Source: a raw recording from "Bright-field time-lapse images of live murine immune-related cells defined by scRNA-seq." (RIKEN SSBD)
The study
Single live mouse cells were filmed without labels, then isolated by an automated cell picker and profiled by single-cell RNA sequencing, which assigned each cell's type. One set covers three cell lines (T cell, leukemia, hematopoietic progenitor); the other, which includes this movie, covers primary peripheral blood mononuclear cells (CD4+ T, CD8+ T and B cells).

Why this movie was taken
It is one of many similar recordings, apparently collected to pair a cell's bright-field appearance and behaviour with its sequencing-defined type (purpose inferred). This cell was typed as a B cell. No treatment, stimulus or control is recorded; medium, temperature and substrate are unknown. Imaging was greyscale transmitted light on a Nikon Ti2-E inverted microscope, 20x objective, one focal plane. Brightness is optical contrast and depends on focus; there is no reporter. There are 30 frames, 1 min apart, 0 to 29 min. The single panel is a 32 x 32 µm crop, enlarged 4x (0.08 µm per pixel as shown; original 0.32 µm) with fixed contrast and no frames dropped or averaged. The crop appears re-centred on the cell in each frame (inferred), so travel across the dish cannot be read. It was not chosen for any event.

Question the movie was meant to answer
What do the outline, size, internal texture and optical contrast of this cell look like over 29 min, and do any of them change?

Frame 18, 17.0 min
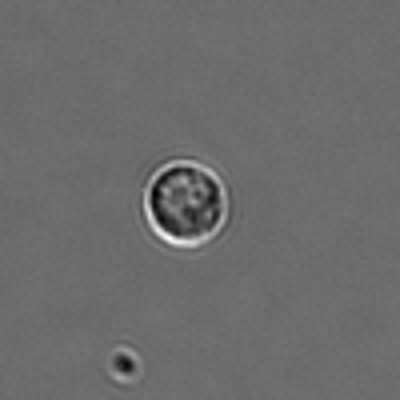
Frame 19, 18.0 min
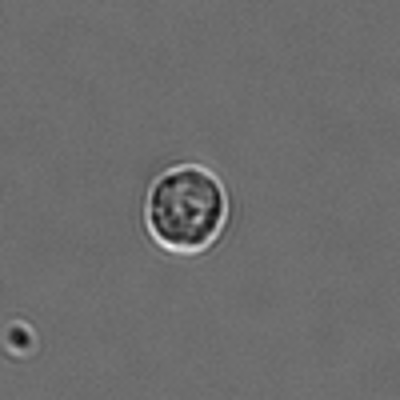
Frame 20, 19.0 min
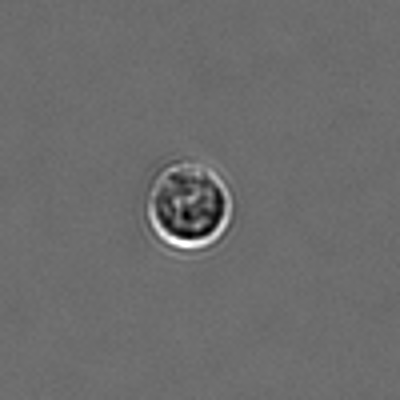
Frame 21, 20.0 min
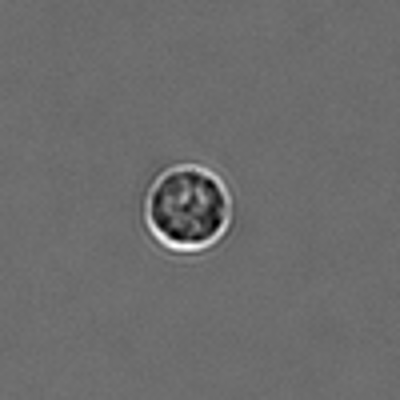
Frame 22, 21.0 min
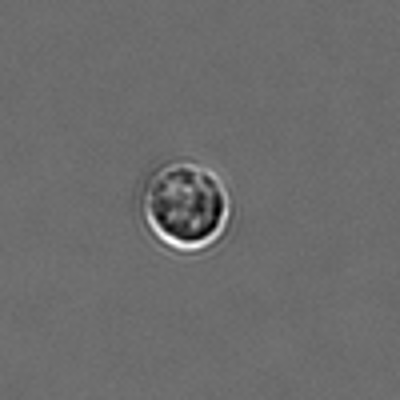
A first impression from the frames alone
Passing bodies all move in nearly the same direction relative to the B cell, suggesting directed drift or flow and at least two late bodies. Seen: estimated from the contact sheets, every short displacement (17-18, 22-23, 23-24, 25-26, 26-27 and 27-28 min, roughly 7-12 µm each) points the same way past the cell, within a spread of about 30 degrees. Only 24-25 min breaks the pattern, with about 27 µm almost backwards. The notes treat the motion as possibly thermal and do not report its direction. Established: independent thermal steps have random directions, although their size here would be ordinary for a particle this small. Inference: the medium flows past the cell, or the cell itself drifts or rolls the opposite way while the crop follows it. The reversal is best read as one body leaving and a second, fainter one entering from the upstream side. A very faint mark at the downstream edge of the crop at 25 min may be the first body leaving. This bears on whether the cell is attached, and it gives a physical cause for its turning.

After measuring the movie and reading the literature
B cell drifts past stationary specks
The specks that seem to stream past this B cell (3 of 3) stay still relative to the image background, while the cell moves about 230 micrometres in half an hour with the tracking crop following it; slow liquid flow is the likely but untested cause.

Two limits come first. No test could decide whether the background texture and specks sit on the dish or in the optics, and nothing carried by the fluid was seen, so flow as the cause is untested.

The first reader saw bodies moving one way past a B cell and proposed either medium flowing past it or the cell drifting while the crop follows. The pattern is there: 6 of 6 short steps, 6.8-11.9 um, within 26 degrees, and one apparent reversal of 27.4 um.

The grey background settles which moves in the image. Its faint texture registers in 29 of 29 steps with the bodies masked. One-step and two-step registrations agree in 28 of 28 cases to 0.8 px. An unrelated-movie control once reached r 0.61, close to the lowest accepted value, so closure carries the weight. In the texture frame 3 of 3 bodies stay put: 0.06-0.35 um in five steps and 0.70 um in the faintest, against a median of 3.8 um for mismatched steps. They are not suspended bodies. The reversal is two marks 36 um apart; the trace of the first leaving is only suggestive.

The cell travels 203 um right and 116 um down, straightness 0.965, at 1.9-13 um/min. The crop hides this and makes fixed marks appear to stream: the apparent motion of the specks is a product of excerpting, while the cell's travel is recovered despite it. Enlargement and fixed contrast would not produce it.

In other movies, 3 of 5 cells drift (one B, one CD8+ T, one CD4+ T) and 2 of 5 (both B) do not. A mark passing relative to a drifting cell was measurable in one, plate8_5, and is fixed to 0.16 um over 8 frames. Two cells both drift and hold still within one movie, which argues against stage motion.

Passive flow is the preferred cause, at about 75% given real movement. The path is nearly straight and all 4 drifting cells head mainly down or down-right. Step scatter agrees with a free sphere near a wall (textbook estimate), but a non-drifting, shape-changing B cell scatters almost as much, so this does not exclude crawling. Elongation also correlates weakly with speed.

The record has no paper, and searches found none. The nearest paper opened, PMC4334969, already treats fluid flow as a tracking artefact and discusses passive references; PMC11355451 aligns frames by background. What is new is only the application to these crops. The first reader's link to cell turning is untested, because rolling cannot be followed at one frame per minute. The result mainly warns that a centred cell need not be attached.

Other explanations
1. Bodies suspended in medium flowing past a fixed cell: rejected; bodies are fixed to the texture, the cell is not. About 2%.
2. One body jumping 27 um back: rejected; two fixed positions 36 um apart. About 2%.
3. Thermal motion of bodies: rejected by sub-micrometre residuals. About 1%.
4. Texture and marks belong to the optics, and the dish or stage moved with an attached cell: not excluded. Near-whole-pixel shifts fit a camera-fixed pattern or a stage that never moved; mosaics from different movies do not match, which is uninformative without overlap. Steps of the two plate 2 cells are uncorrelated (-0.10, 0.09), so no shared stage jitter there, if filmed together. Against: plate6_82 and plate1_15 cells both drift and hold still in one movie. About 10%.
5. Active crawling: not excluded. Straight path and round shape argue against it; speed, scatter and the weak elongation-speed correlation do not. About 20% given real movement.
6. Sliding down a tilted floor: my estimate needs 15-20 deg tilt. About 3%.
7. Crop re-centring errors: rejected; the cell stays within a few pixels while the texture moves 6-41 px per frame. Under 1%.

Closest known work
PMC4334969 (passages opened), the nearest: T-cell tracking in tissue; names fluid flow and sample movement as drift and discusses static structures and passive particles as references. Same: a passive reference to separate drift from directed migration. Differs: two-photon lymph-node imaging, T cells, no re-centred crop.
PMC11355451 (passages opened): fiduciary-free frame alignment following the background scene, not single cells. Same: background registration. Differs: corrects stage drift.
PMC8655078 (opening only, not opened): bright-field registration for super-resolution.
PMC11520405 (passages opened): immune-cell speeds above 10 um/min, as a focus problem.
Left as new: only the application, recovering travel hidden by these re-centred crops. No paper on drift in this dataset was found.

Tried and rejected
Cross-movie mosaics for a camera-fixed pattern: best 7.5 (main against plate8_5) with flipped controls up to 7.0; odd/even positive control 56; uninformative. Sub-pixel fractions: near-integer, ambiguous. Same-plate step correlation: none, but simultaneous filming is unknown. Unrelated-movie control reached r 0.61, close to the lowest accepted 0.62. Mark detector found nothing above 5 SD in plate6_82 and plate1_15. Long axis against motion: mean 65 deg, i.e. not along motion, but the outline is dominated by an uneven halo, so not used. Step scatter as proof of passive motion: dropped, because plate2_85 shows similar scatter without drift. Rolling: not testable at one frame per minute.

